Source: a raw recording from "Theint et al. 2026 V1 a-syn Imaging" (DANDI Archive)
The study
Lewy body dementias involve alpha-synuclein aggregates in cortical neurons and impaired visual perception. The authors inject primary visual cortex (V1) of Thy1-jRGECO1a mice with alpha-synuclein pre-formed fibrils, which seed aggregates, or a control solution, and image the awake mice through a cranial window over the following months.

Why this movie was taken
It is one of many recordings collected to compare spontaneous and visually evoked activity; it was not chosen for what it shows and may be uneventful. Mouse 341, awake and head-fixed before a black screen, 1 month after injection; the file does not say which injection. Upper layers of V1, two-photon. jRGECO1a is a red calcium indicator that brightens in neurons and their processes when they fire; it does not report aggregates. Left: fluorescence. Right: the same field as rise above each pixel's 30th percentile in the clip (0 to +91%), smoothed; faint flickering grain is photon noise. 150 frames, 0 to 59.6 s, about 0.4 s apart, each averaging 4 raw frames at 10 Hz, so fast events are blurred. 1.1 µm per pixel. Aligned in-plane; motion in depth and bleaching uncorrected. Excerpt of a longer recording.

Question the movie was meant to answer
Which V1 neurons are active without a visual stimulus, how often, and how strongly?

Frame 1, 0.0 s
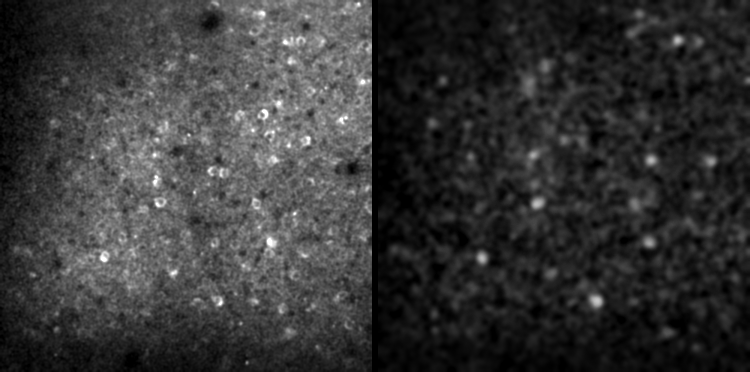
The neurons here sit in the upper layers of V1 and are probably mostly excitatory pyramidal cells, to which Thy1-jRGECO1a expression is mainly limited (PMC6181368). When such a cell spikes, voltage-gated channels let calcium in, and jRGECO1a brightens within a fraction of a second. It then fades with a half-decay of roughly 0.1 to 0.2 s in other Thy1-jRGECO1a mice (PMC6181368), so one 0.4 s frame can span most of a brief transient. Many somata look like rings because the indicator fills the cytoplasm and is largely kept out of the nucleus. The haze between them is neuropil, unresolved dendrites and axons, while the larger dark gaps are probably blood vessels.

With only a black screen, firing must come from recurrent cortical input, thalamic drive and the animal's arousal or movement. The recording asks whether this spontaneous activity is altered by seeded alpha-synuclein, though neither the aggregates nor this mouse's injection can be identified here.

At the start, about eight scattered somata stand strongly above their own baseline, on top of a weak rise of roughly 11 to 14% in the neuropil of every part of the field. The network is therefore probably in a mildly shared active state rather than purely scattered firing. Several bright rings, including an adjacent pair near mid-field, show little rise, so resting brightness reflects indicator level or resting calcium as well as firing. One frame cannot separate fresh spiking from decaying calcium.

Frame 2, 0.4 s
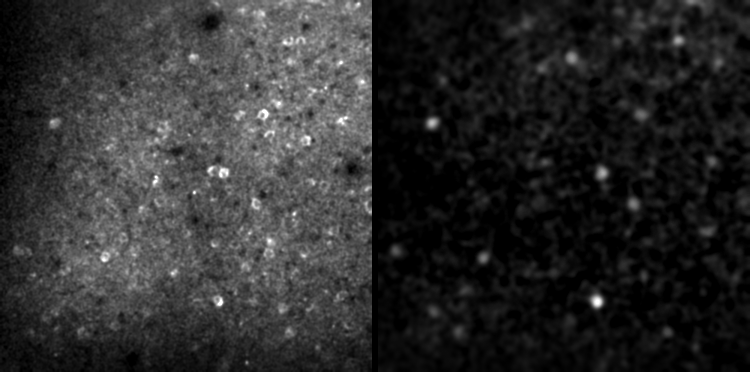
The set of active neurons partly turns over within 0.4 s as the weak shared elevation subsides. The neuropil falls from about 11 to 14% above baseline to about 2 to 6%, probably because common synaptic drive wanes. Neighbouring cells fire at different times: the right-hand cell of the mid-field pair climbs from about 20 to 55% above its baseline, probably on a short burst, while its partner hardly changes. One soma toward the dim left margin and another in the upper field appear.

The strongest cell, low in the field, grows brighter still and reaches the display ceiling, consistent with continued firing. The lower-left ring fades, as expected when calcium is cleared.

Several other somata, including one left of centre, drop almost to background. With a half-decay of 0.1 to 0.2 s reported for this indicator in Thy1 mice (PMC6181368), ordinary calcium clearance is fast enough to explain that. The tissue's fine resting texture is equally well preserved in both frames, so a depth shift is not needed, although a small one cannot be excluded.

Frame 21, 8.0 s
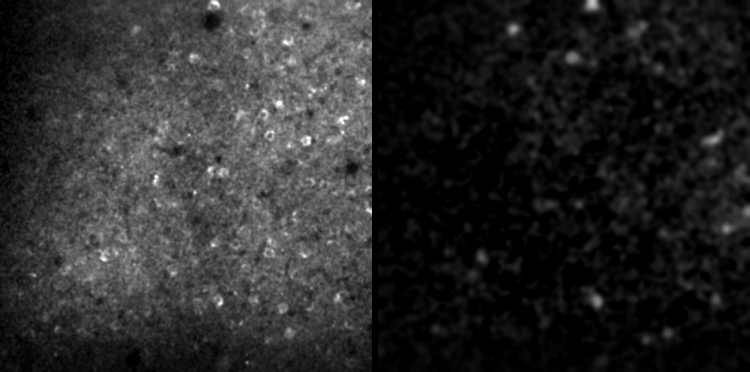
Spontaneous firing stays sparse and intermittent, with the field passing through a lull before a different set of neurons lights up. From 3.6 to 5.6 s the neuropil sits near its lowest and most frames hold almost no active soma, probably a brief drop in shared cortical drive. The lull is not complete: at 4.8 s a cell at the right margin and two sources left of centre still fire.

Activity then returns cell by cell. Two lower-left somata burst at 6.0 s, one to the display ceiling, and a soma beside the upper vessel and others near the right margin brighten at 7.6 s and are already weaker at 8.0 s.

Some cells recur. The right-hand cell of the mid-field pair rises on and off until 3.2 s, is near baseline through the lull, peaks again at 6.4 s and is down by 7.2 s, while its partner changes little: repeated bursts in one cell, not shared input to both. The strongest low cell fires through 0.8 s, falls at 1.2 s and returns more weakly at 2.8 and 8.0 s.

That low cell, the upper-field soma and the lower-left ring are all raised at both 0.4 and 8.0 s. They may share input, but two coincidences cannot establish a co-active group.

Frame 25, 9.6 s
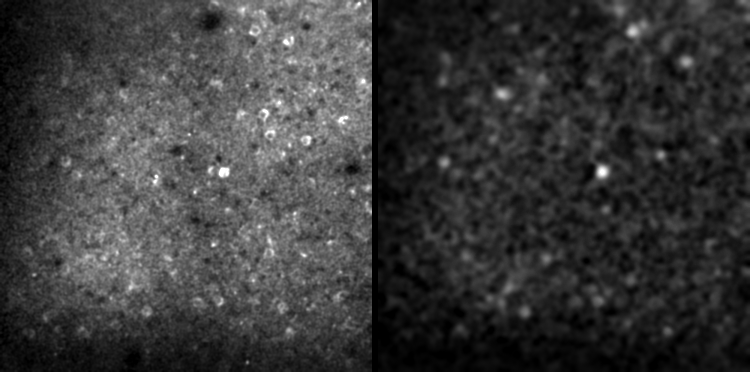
The right-hand cell of the mid-field pair now fires its strongest burst so far, and the network then enters a broad shared rise. The cell is only slightly raised through 8.4 s, jumps to the display ceiling by 8.8 s and stays there to 9.6 s. Since jRGECO1a in Thy1 mice halves in 0.1 to 0.2 s (PMC6181368), this plateau probably reflects continued spiking. Its partner again hardly changes and neighbouring rings remain in view, so a focus shift is an unlikely cause.

Other somata show briefer events at staggered times. One below the pair peaks at 8.4 s, is slightly weaker at 8.8 s and is near baseline by 9.2 s, as expected after a short burst. One in the upper left rises at 8.8 s and is lost by 9.6 s.

By 9.6 s the neuropil rises across the whole field, by about 13 to 19% and slightly more on the left, and many somata are raised together. Blood vessels change proportionally less than nearby tissue, which suits a calcium signal, probably from shared synaptic and axonal activity. The soma beside the upper vessel and the lower-left ring have meanwhile returned to their faint resting level, which looks like the end of their own events rather than loss from the plane.

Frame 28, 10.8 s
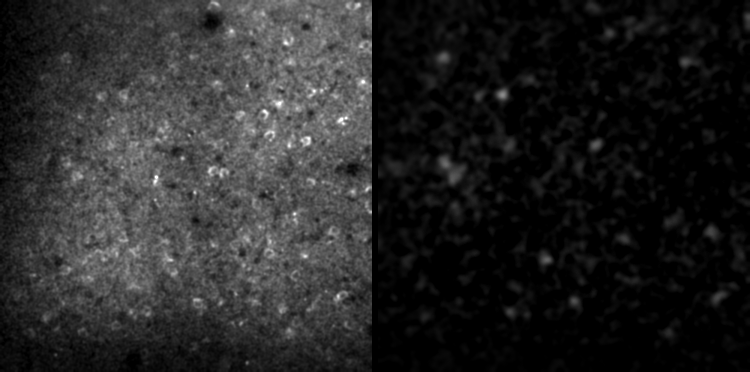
The network's broad shared activity lasts until about 10.0 s, recruits scattered neurons across the field, and then slides into a lull. Neuropil stays 10 to 17% above baseline at 10.0 s, and about eleven somata stand more than 30% above their surroundings, the most so far. Shared drive is probably carrying several cells to threshold as others drop out.

The strong burst in the right-hand cell of the mid-field pair is ending: saturated at 9.6 s, it is still about 29% above baseline at 10.0 s, partly from the raised neuropil, and close to baseline by 10.8 s. That fall is ordinary for calcium clearance with this indicator once spiking stops.

At 10.0 s a soma low in the field, left of centre, surges and then falls steeply by 10.4 s, compatible with a brief burst. An upper-left soma, already rising at 9.6 s, also peaks at 10.0 s but fades gradually through 10.8 s, so it probably adds a few more spikes as it declines.

By 10.8 s neuropil is back near baseline across the field and only one or two somata stay raised, probably because common drive has ended. Rings return to their resting brightness together, so the lull can be explained by activity without a change of focus.

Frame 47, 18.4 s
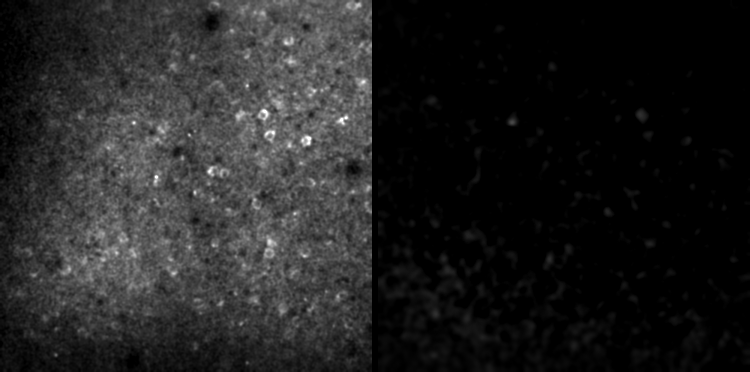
The network makes a brief shared rise, breaks into separate bursts, then sinks into a quiet state interrupted by single cells. Neuropil is already up at 11.2 s and still modestly raised at 12.0 s, while three neurons join in sequence: the soma just below the mid-field pair rises at 11.2 s and saturates at 11.6 s, the right-hand cell of the pair surges at 11.6 s, and a ring to their upper right surges only at 12.0 s. This suggests a common drive, perhaps arousal or recurrent input, reaching each cell at a different moment.

The coupling is loose. The right-hand cell keeps firing to 12.8 s after the others fall, and it surges again at 14.4 s and 16.4 s without them, while the upper-right ring rises at 16.0 s without it. The pair's left-hand cell is weakly raised at 12.8 and 13.2 s, so it is not wholly silent.

Neuropil is near baseline at 17.2 s, yet a low-right ring bursts at 17.6 s and the upper-right ring at 18.0 s, when neuropil lifts slightly. By 18.4 s no soma is clearly raised. The rings remain in place at their resting brightness, so lower activity is the simplest reading of this lull.

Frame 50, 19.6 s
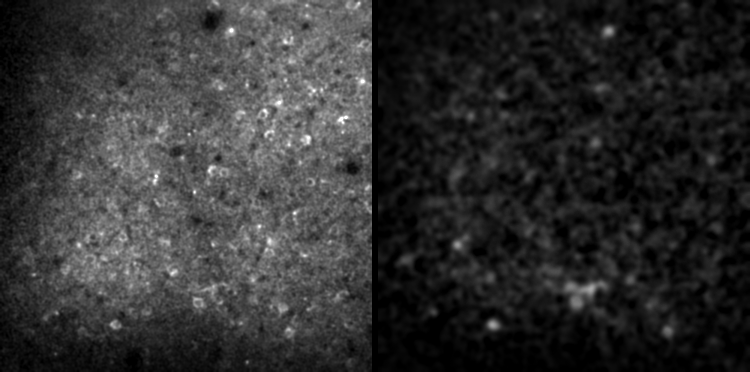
The lull mostly persists until 19.2 s, broken at 18.8 s by one compact source below and right of the mid-field pair. It is back near baseline one frame later, so it is probably a brief event in a small soma or a process crossing the plane.

By 19.6 s the neuropil lifts by about 6 to 10% across nearly the whole field, and scattered somata brighten, including one to the right of the upper vessel, two at lower left and one low on the right. A low-field ring also rises beneath a branching, dendrite-like process, though whether they belong to one cell is unclear. Shared synaptic drive could be returning, but unlike the 12.0 s rise, this one leaves the right-hand cell of the pair and its neighbours quiet.

Depth motion is a real rival here: the tissue's fine texture changes more across this step than across any earlier one, just as the low ring and branch newly appear. The brightened lower-left and vessel-side cells are not the ones active together at 0.4 and 8.0 s, which both stay at rest, so this rise neither supports nor weakens the idea that those form a co-active group.

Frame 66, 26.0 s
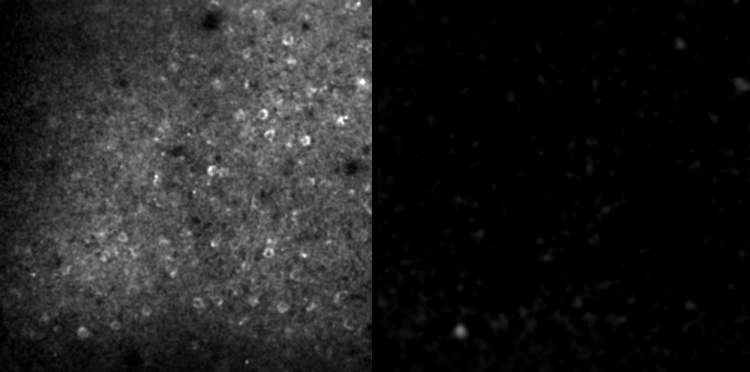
The network runs through a relay of brief bursts, partly carried on two weak shared rises, and then falls abruptly into a deep lull. The low-field ring saturates at 20.0 s, dips at 20.4 s and saturates again at 20.8 s, so it fires at least two bursts. The main arm of the branch above it fades as the ring first peaks, although a shorter arm on the left stays raised to 20.8 s, so their link remains uncertain. A soma beside the upper vessel bursts alone at 20.4 s.

Neuropil drops by 21.6 s, lifts broadly again at 22.0 and 22.4 s, and at 22.4 s the right-hand cell of the mid-field pair surges together with a soma below and right of it. By 22.8 s the first is half gone and the second near baseline, as expected of calcium clearance after a short burst.

Upper-right and far-left cells then burst at 23.6 s, a low-right ring at 24.0 and 24.4 s while neuropil is low, and two far-left neighbours at 24.8 s, when neuropil lifts on the left. Such bursts probably reflect cell-specific input on top of weak shared drive.

A last diffuse rise at 25.6 s is gone one frame later, leaving only a lower-left soma raised at 26.0 s. The upper-right rings remain visible, so waning drive is the likeliest cause.

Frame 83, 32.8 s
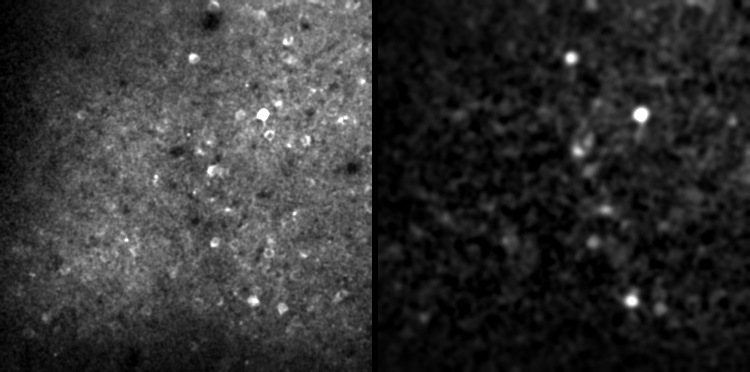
The network leaves its lull through scattered firing, gives two strong solitary bursts, and ends in the strongest simultaneous activity since 26.0 s. Low-right cells are raised at 26.4 to 27.2 s. At 28.8 s a compact upper-right soma surges almost to the display ceiling with quiet neuropil and is still about half raised at 29.6 s, so it probably keeps spiking. By 30.0 s nearly all somata are quiet.

Neuropil lifts broadly at 31.6 s as the soma below the mid-field pair rises. That soma peaks near the ceiling at 32.0 s and falls with the neuropil by 32.4 s. Drive then returns within one frame: at 32.8 s one upper-right ring, a soma below the upper vessel and one low in the field are all strongly raised. Shared drive may have brought several cells to threshold together, but most neighbours stay weak, so cell-specific input probably selects which ones burst.

The upper-right cell is the best case for real firing: it stayed in view as a plain ring, then brightens until its dark nucleus is filled in, probably by out-of-focus cytoplasmic signal, while adjacent rings hardly change. The soma below the vessel has a very faint resting ring, so a burst alone would make it seem to appear. The mid-field pair's right-hand cell shows little rise, so it is not tied to this event.

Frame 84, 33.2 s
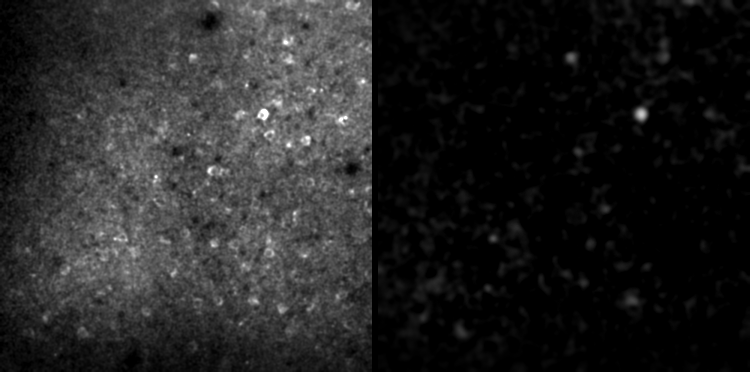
The shared activity collapses within one frame, and the upper-right cell is left as the only strongly raised soma. Its signal drops from saturation to about two-thirds of the display ceiling, and its dark nucleus shows again inside a bright ring in the same place. Such a slow fall suggests it kept firing a few spikes after the main burst, and supports the earlier reading of real activity.

The soma below the upper vessel falls from about 90% above baseline to 32%, and the low-field soma from saturation to about 22%, in the same 0.4 s. Half-decay in Thy1-jRGECO1a mice is only 0.1 to 0.2 s (PMC6181368), so these declines are what calcium clearance predicts once spiking stops. Neuropil returns to baseline in every part of the field at the same moment, so shared drive has probably ended. The fine texture of the tissue is well preserved across this step, and a change of focus is not needed to explain it.

A faint streak below the upper-right cell disappears too. It may be a dendrite, but a similar streak below the upper-vessel soma makes motion blur possible.

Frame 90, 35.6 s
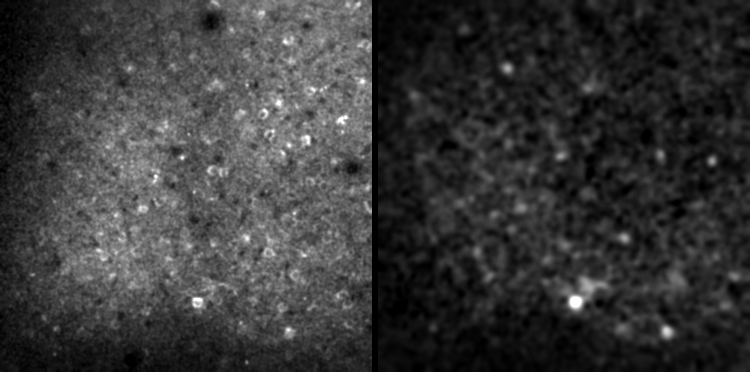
The network falls nearly silent at 33.6 s, then neurons fire in a staggered series until broad activity returns. The upper-right cell finishes its calcium decay, back near baseline but still a visible ring. At 34.0 s a soma below the mid-field pair jumps to saturation, holds at about two-thirds of the ceiling at 34.4 and 34.8 s, then fades to near baseline by 35.6 s. That plateau outlasts a single jRGECO1a transient, so the cell probably keeps spiking after its first burst, and because neuropil stays mostly low this favours cell-specific input. A low-right soma rises at 34.4 s and stays raised through 35.6 s, also suggesting repeated spiking.

Neuropil lifts from 35.2 s and by 35.6 s reaches about 9 to 16% above baseline, with many somata raised across the field, probably because shared drive returns. A low-field ring, already rising at 35.2 s, saturates at 35.6 s with a branching process above it. This looks like the ring and branch of 19.6 s, so their joint return partly revives the idea that they belong to one cell. However, the tissue's fine texture shifts slightly around 35.2 s, so a small depth change could have brought the branch into view.

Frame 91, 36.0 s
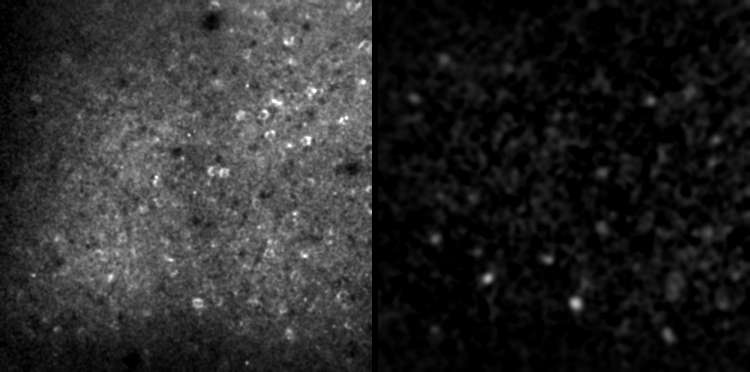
Shared activity collapses within 0.4 s, leaving a few separately raised cells. Neuropil falls from about 9 to 16% above baseline to 2 to 4% across the field, probably because common synaptic drive drops. The low-field ring leaves saturation but stays about 60% raised and in place, so calcium is being cleared after the burst, perhaps with some further spikes.

The branch above that ring fades to a faint trace, from about 60% to near the surrounding level. Thin dendrites often clear calcium faster than somata because of their high surface-to-volume ratio, so this fits one cell, but the branch could equally have left the plane. The low-right soma also weakens by about half, so its run of spiking is probably ending.

Meanwhile a lower-left soma rises as the neuropil falls, with a weaker one to its right, and the right-hand cell of the mid-field pair lifts by about a quarter. These are probably cell-specific bursts. The ring of that right-hand cell looks clearer because it is active, while several left and upper somata fade with the shared rise, so this turnover does not by itself show a depth shift.

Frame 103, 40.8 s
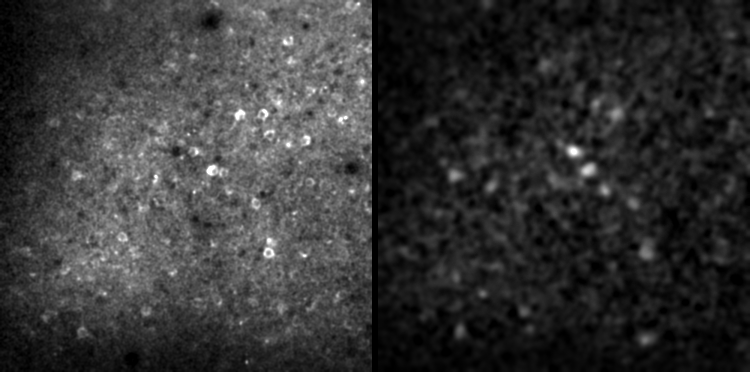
The network stays mostly quiet, interrupted by one strong solitary burst, and then activity returns across the field. A soma in the lower field, right of centre, saturates at 37.6 s with its nucleus filled in and is still saturated at 38.0 s, then falls to a weakly raised ring by 38.4 s and is near baseline by 39.2 s. Its ring stays in place before and after, so a real burst with continued spiking, followed by calcium clearance, is likely. Neuropil is only weakly raised at its peak and absent at 38.4 s, which favours cell-specific input.

Two adjacent left-side somata brighten at 40.0 s and strengthen at 40.4 s, when the right-hand cell of the mid-field pair also rises a little. By 40.8 s neuropil lifts broadly, by about 9 to 12%, and the left-hand cell of the pair and a soma just above it are strongly raised, with weaker cells below. Shared drive may be recruiting them. The left-hand cell is therefore more than the weakly active partner described earlier. Its right-hand neighbour is meanwhile back at its resting brightness and the upper-right rings stay bright, one of them more so, so this group probably reflects real firing rather than a change of plane.

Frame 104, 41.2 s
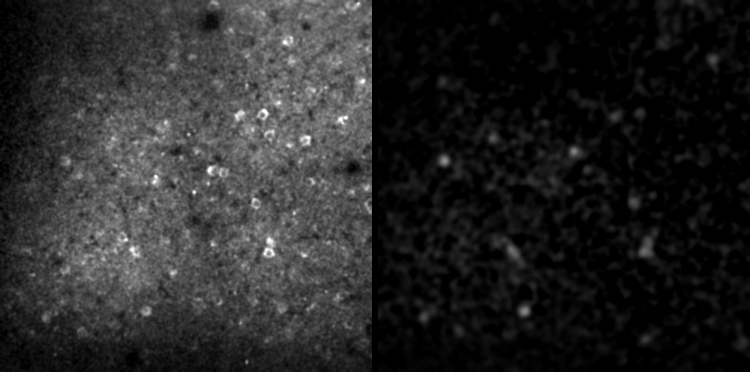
The shared activity collapses within 0.4 s, as neuropil falls from about 9 to 12% above baseline to a few percent, most completely toward the upper right, probably because common synaptic drive ends. The left-hand cell of the mid-field pair drops from about two-thirds above its baseline to 13%, and its filled-in centre opens into a ring again. The soma just above it falls from near saturation to about 40%. With half-decays of 0.1 to 0.2 s reported for jRGECO1a in Thy1 mice (PMC6181368), both declines fit calcium clearance after a burst.

The pair's right-hand cell keeps almost the same resting ring in both frames. That argues against a plane shift having created the left-hand cell's signal, and supports a real burst there: two touching cells in the same plane, one firing and one silent.

A soma below and right of the pair and the lower right-of-centre ring stay modestly raised in place, compatible with slower calcium clearance or a few further spikes. A far-left soma that was active at 40.4 s brightens again, so it probably fires repeatedly, and a low-field soma left of centre is also raised.

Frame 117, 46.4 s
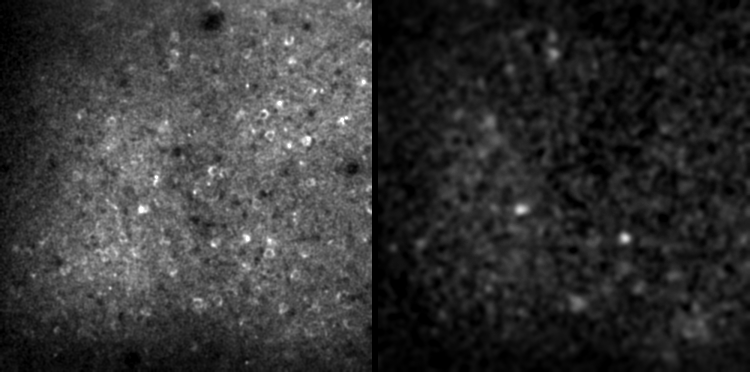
The network stays in a mostly low state for several seconds while single neurons fire in turn, then shared activity returns. A weak neuropil lift at 41.6 s is gone by 42.0 s, leaving a lower-left soma raised through 42.4 s and weaker by 42.8 s, while somata on either side of the upper vessel fire briefly at 42.4 and 42.8 s. A soma below that vessel follows at 44.4 and 44.8 s.

A compact soma left of centre brightens by 44.0 s, dips, saturates at 45.2 s, dips at 45.6 s and strengthens again to 46.4 s. Such repeated rises in one place are too long for single jRGECO1a transients, so it is probably spiking in repeated bursts.

The low-field soma left of centre saturates at 44.8 and 45.2 s with its nucleus filled in, is a weaker ring at 45.6 s and is close to baseline by 46.4 s, as expected from a burst followed by calcium clearance. Neuropil stays low, favouring cell-specific input.

At 46.4 s neuropil lifts broadly, by about 7 to 13% and least at the upper right, and a small source below and right of the mid-field pair brightens. The pair's right-hand ring is fainter than at 44.0 s and the fine texture shifts at this step, so a small depth change may contribute.

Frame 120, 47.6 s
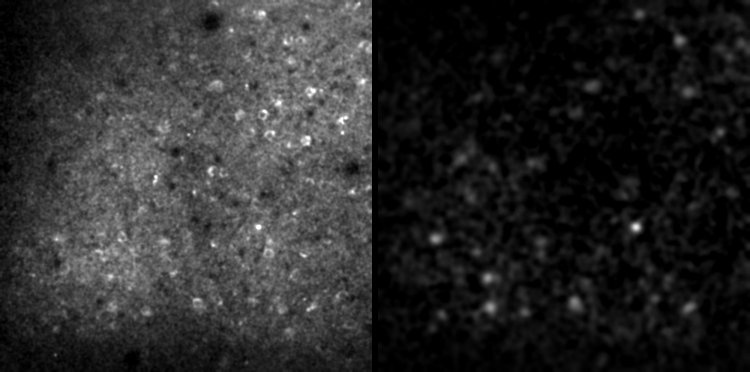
The network reaches its strongest shared rise and then loses it, with neurons recruited in a staggered order. Neuropil climbs to about 12 to 22% above baseline at 46.8 s and several somata surge together. A ring low in the field, near the midline, weakly raised at 46.4 s, saturates at 46.8 and 47.2 s. A low-right soma and one below and right of the mid-field pair also approach the display ceiling at 46.8 s, and a soma in the upper left is strongly raised. A broad upper-field soma follows only at 47.2 s. Since the low ring was already visible in place, a real burst with continued spiking is the best reading there.

The brain probably also moves at this moment: at 46.8 s the fine texture and several upper-right rings blur, and they sharpen again by 47.6 s. Single-frame gains and losses at 46.8 s are therefore uncertain, including the sudden fall of the soma left of centre.

By 47.6 s neuropil is near baseline and the ring is down to about 40%, an ordinary decline for jRGECO1a once spiking stops. A compact source below and right of the pair is active at 47.6 s, about 16 µm from the one at 46.4 s, so it is probably a different cell.

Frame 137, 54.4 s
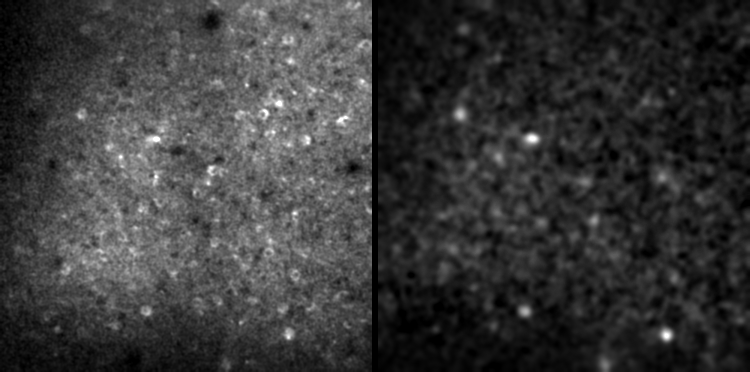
The network falls almost silent from 48.8 to 49.6 s, fires through staggered bursts, then regains shared activity. In the middle of this lull the left-hand cell of the mid-field pair begins to rise and reaches the display ceiling at 49.6 s, practically alone and with neuropil at baseline. It fires again at 51.2 s while its neighbour stays at rest: clear evidence of its own cell-specific input.

A compact soma left of centre is active from 50.0 to 51.6 s, dips, then bursts again at 53.2 and 53.6 s. A low-field soma left of centre is weakly raised at 50.0 s, fires from 51.6 to 52.4 s, dips at 52.8 s and saturates again at 53.6 and 54.0 s before weakening at 54.4 s, so it probably fires two prolonged bursts. An upper-right ring saturates in place at 51.6 s, when neuropil lifts briefly, fades through 52.0 s and is near baseline by 52.8 s, so these cells probably received different input.

By 54.4 s neuropil lifts nearly everywhere, by about 9 to 16%. A soma above and left of the pair, active at 51.2 s, surges again, and a low-right soma saturates. The fine texture shifts modestly at this step, so depth motion may add to the apparent recruitment.

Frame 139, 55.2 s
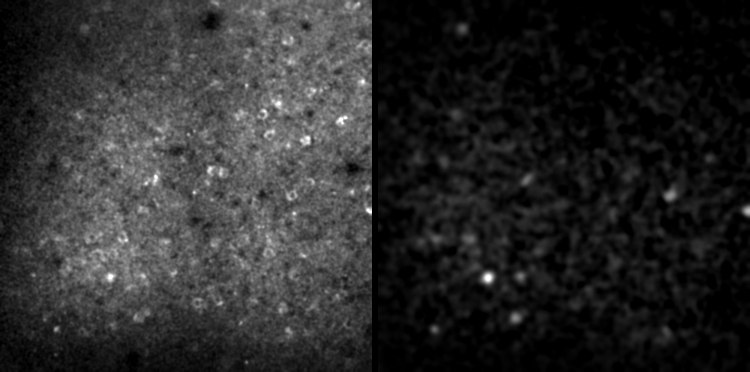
The network's shared activity dies away in two steps rather than one, while a few neurons start their own bursts. Neuropil falls from about 9 to 16% above baseline to 5 to 11% at 54.8 s and 1 to 8% at 55.2 s, probably as common synaptic drive wanes. The low-right soma falls from near saturation to about half at 54.8 s and to 20% at 55.2 s, still a faint ring, so it probably adds a few spikes before calcium is cleared. The soma above and left of the mid-field pair weakens more slowly at first, then drops to baseline by 55.2 s.

Against this decline, a compact lower-left soma appears at 54.8 s and saturates by 55.2 s, so it probably receives its own input. The soma just below the pair and one to its right are raised at 54.8 s, and a soma at the right margin brightens only at 55.2 s.

Depth motion remains a rival: the pair's right-hand ring becomes clearer without a rise in that cell, and the low-field soma left of centre gives way to a source about 12 µm away, probably a different cell, so its decay cannot be followed with confidence.

